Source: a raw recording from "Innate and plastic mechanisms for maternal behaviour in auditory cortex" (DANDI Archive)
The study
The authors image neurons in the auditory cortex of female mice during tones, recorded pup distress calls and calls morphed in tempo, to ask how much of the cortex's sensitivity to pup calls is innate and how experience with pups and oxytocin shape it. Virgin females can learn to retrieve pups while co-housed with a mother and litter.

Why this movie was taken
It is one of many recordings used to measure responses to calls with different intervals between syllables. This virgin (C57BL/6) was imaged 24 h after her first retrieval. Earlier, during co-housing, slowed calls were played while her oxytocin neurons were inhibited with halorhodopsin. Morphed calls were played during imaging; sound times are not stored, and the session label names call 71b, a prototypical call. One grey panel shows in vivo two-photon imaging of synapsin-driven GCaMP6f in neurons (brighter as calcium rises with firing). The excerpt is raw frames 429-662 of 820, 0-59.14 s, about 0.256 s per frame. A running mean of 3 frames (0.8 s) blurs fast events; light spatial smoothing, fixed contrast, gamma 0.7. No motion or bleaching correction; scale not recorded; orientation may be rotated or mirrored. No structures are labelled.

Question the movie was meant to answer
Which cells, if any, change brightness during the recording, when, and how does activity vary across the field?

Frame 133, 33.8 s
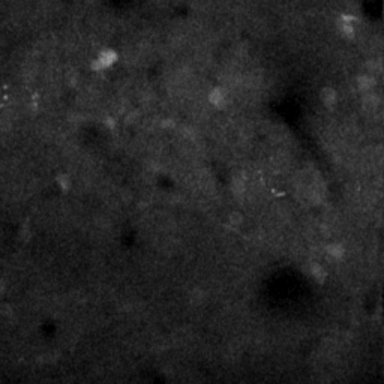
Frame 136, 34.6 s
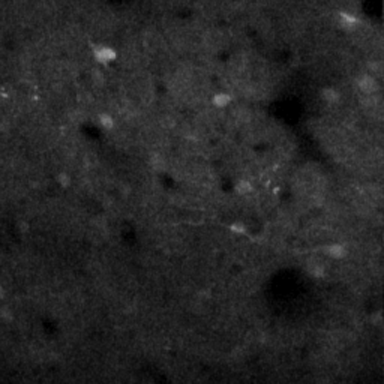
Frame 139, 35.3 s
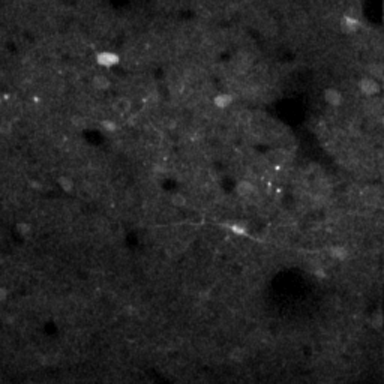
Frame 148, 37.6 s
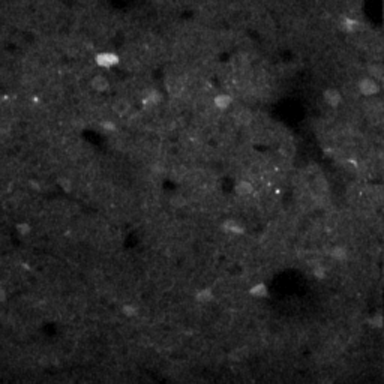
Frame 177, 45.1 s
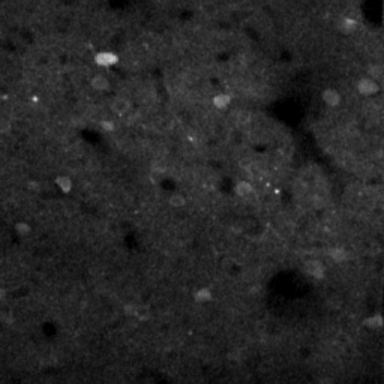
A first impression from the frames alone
One neuron becomes conspicuous with its dendrites after both brain movements. Frames: the neuron is nearly invisible in the first 30 s. It stands out with two-sided processes at 34.6-35.6 s, fades to a faint soma by about 38-40 s while nearby vessels stay still, and is again among the brightest somata at 58-59 s after the second movement. Its fall after 35.6 s happens in steady tissue, so a real calcium transient is likely. Inference: it may fire with locomotion, facial movement or arousal. The earlier summary reports brightening after three of five movements in another recording of this field, so the link is not invariable. Such a cell could be mistaken for a call-responsive cell. Caveat: its rises overlap movement and depth change, and its two-part soma leaves a possible second cell.

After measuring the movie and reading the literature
Neuron pair sometimes lights up after brain jolts
In a mouse hearing pup calls, two touching brain cells lit up after both brain jolts in this clip, but the main cell did so after only two of seven jolts in two other clips of the same spot, so the brightening is real activity while its link to movement is unproven.

The test that would settle this cannot be run: sound times, face, pupil and locomotion were not stored. The test that could be run on independent recordings is not significant. What follows is a real signal with an unproven cause.

A small neuron in the auditory cortex of a virgin female that had begun retrieving pups was reported to light up after each of two brain movements. It does, in 2 of 2. Faint through frame 125, it brightens to 2.4 times above baseline as the tissue settles after the jolt at frames 127-136, shows processes on both sides, and fades by about frame 160. After a larger jolt at 218-229 it reaches 3.3, with dendrites, and the clip ends.

A jolt can bring a brighter plane into focus. With the cell masked out, settled frames after both jolts match quiet frames as well as quiet frames match each other, and in the matches the cell is dim. Neighbouring regions stay flat while it fades. So these are calcium transients. Their first frames lie inside the movement, have no matched plane, and are blended by the three-frame average, so onset times are uncertain.

The two-part soma is probably two touching cells: the left one peaks later and, in two other recordings of this field, is nearly uncorrelated with the right, although in this clip the correlation is 0.78.

Is movement the cause? All four large transients of the right cell in three recordings start in movement windows, and it is the only one of 19 repeatedly active regions of which that is true. But this clip suggested the idea. In the other two recordings it follows 2 of 7 movements (joint p 0.063; left cell 0.155), one modest transient came without a jolt, small movements do not predict it, and across the field only 26 of 165 large onsets fall in movement windows, about chance. Other mice show no consistent rise after movement. I put an association with movement or arousal at 45%, coincidence at 35%; a sound that drove the cell, the animal or both is untested.

The biology is familiar. Brief twitches modulate a subset of mouse auditory cortex neurons, often differently when sound triggers the twitch (PMC13326863), and many cells raise ongoing activity during running (PMC10499203). What is new is only this pair of cells, and it is not established. The source paper could not be opened; the record mentions nothing of it. By inference, without sound and movement records such a cell could pass as call-responsive.

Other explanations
1) Coincidence: a sparsely firing cell picked out because it happened to follow movements. For: held-out 2 of 7, p 0.063; no enrichment across cells (26 of 165 onsets); one transient without a jolt. Against: 4 of 4 large onsets in windows, unique among 19 regions. About 35%.
2) Sound drives the cell, the movement or both. Calls were played but not timed, so untested. PMC13326863 shows that sounds can evoke twitches like spontaneous ones. About 17%.
3) Depth or focus change as the whole account. Against: plane-matched frames in both events, and flat neighbours during the decay. It may still shape the onsets, which have no matched plane. About 3%.
4) One cell with a two-part soma. Against: different peak times, quiet-frame correlation 0.11-0.14 in two recordings; for: 0.78 in this clip. About 10%; a question of identity, separate from the causes above.

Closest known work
Nearest, PMC13326863 (passages read): a subset of layer 2/3 auditory cortex neurons in mice is modulated by brief whisking with whole-body twitches; 40% of those excited by spontaneous whisking were not significantly modulated by sound-triggered whisking. Same: a sparse, context-dependent subset active around brief movements. Differs: whiskers and pupil filmed, sounds timed, thousands of events; here movement is inferred from image shifts, in nine events. Left as new: only this pair of cells in this mouse, and not established.
PMC10499203 (passages read): locomotion has diverse effects on layer 2/3 cells and many raise ongoing activity; locomotion was measured.
PMC6751373 (passages read): heterogeneous effects on auditory cortex units, some elevated; electrophysiology on a treadmill.
PMC7318612 (passages read): axial motion changes fluorescence mainly in small structures, little in somata; the artefact tested here.
PMC8058405 (listing only, not opened): locomotion effects not mediated by VIP cells.

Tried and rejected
Depth artefact: rejected for settled frames of both events, not for onsets. A cell that fires after every movement: rejected, R misses 5 of 7 held-out movements. Pooled p 0.0005 as proof: rejected; it includes the discovery clip, and in the same test 11 of 189 regions had p below 0.01 and 24 below 0.05. Field-wide surge: not seen; 4-8% of regions active after movements against 2-9% before, and 26 of 165 large onsets in windows. Other mice: the 19-28% after movements in a check had no baseline; a check gives before/after of 31/27, 19/28, 19/21 and 6/19%, with 14-20% in all-quiet windows, so no consistent rise. Event threshold: from 0.05 to 0.15 R stays 2 of 2 and 2 of 5, with 0 of 1 to 0 of 5 in rec_15981223; at 0.03 it is 1 of 3, 2 of 7 and 0 of 10.
Processing: the 3-frame mean blends planes (the ring over the process at 133-135 and 222-225 is likely such a blend) and moves an onset by about one frame, but cannot make a decay of over 10 frames. Display clipping lowers peaks, it does not create them. Excerpting matters most: 232 of 820 frames with two movements, ending mid-event, can make an occasional coincidence look like a rule.

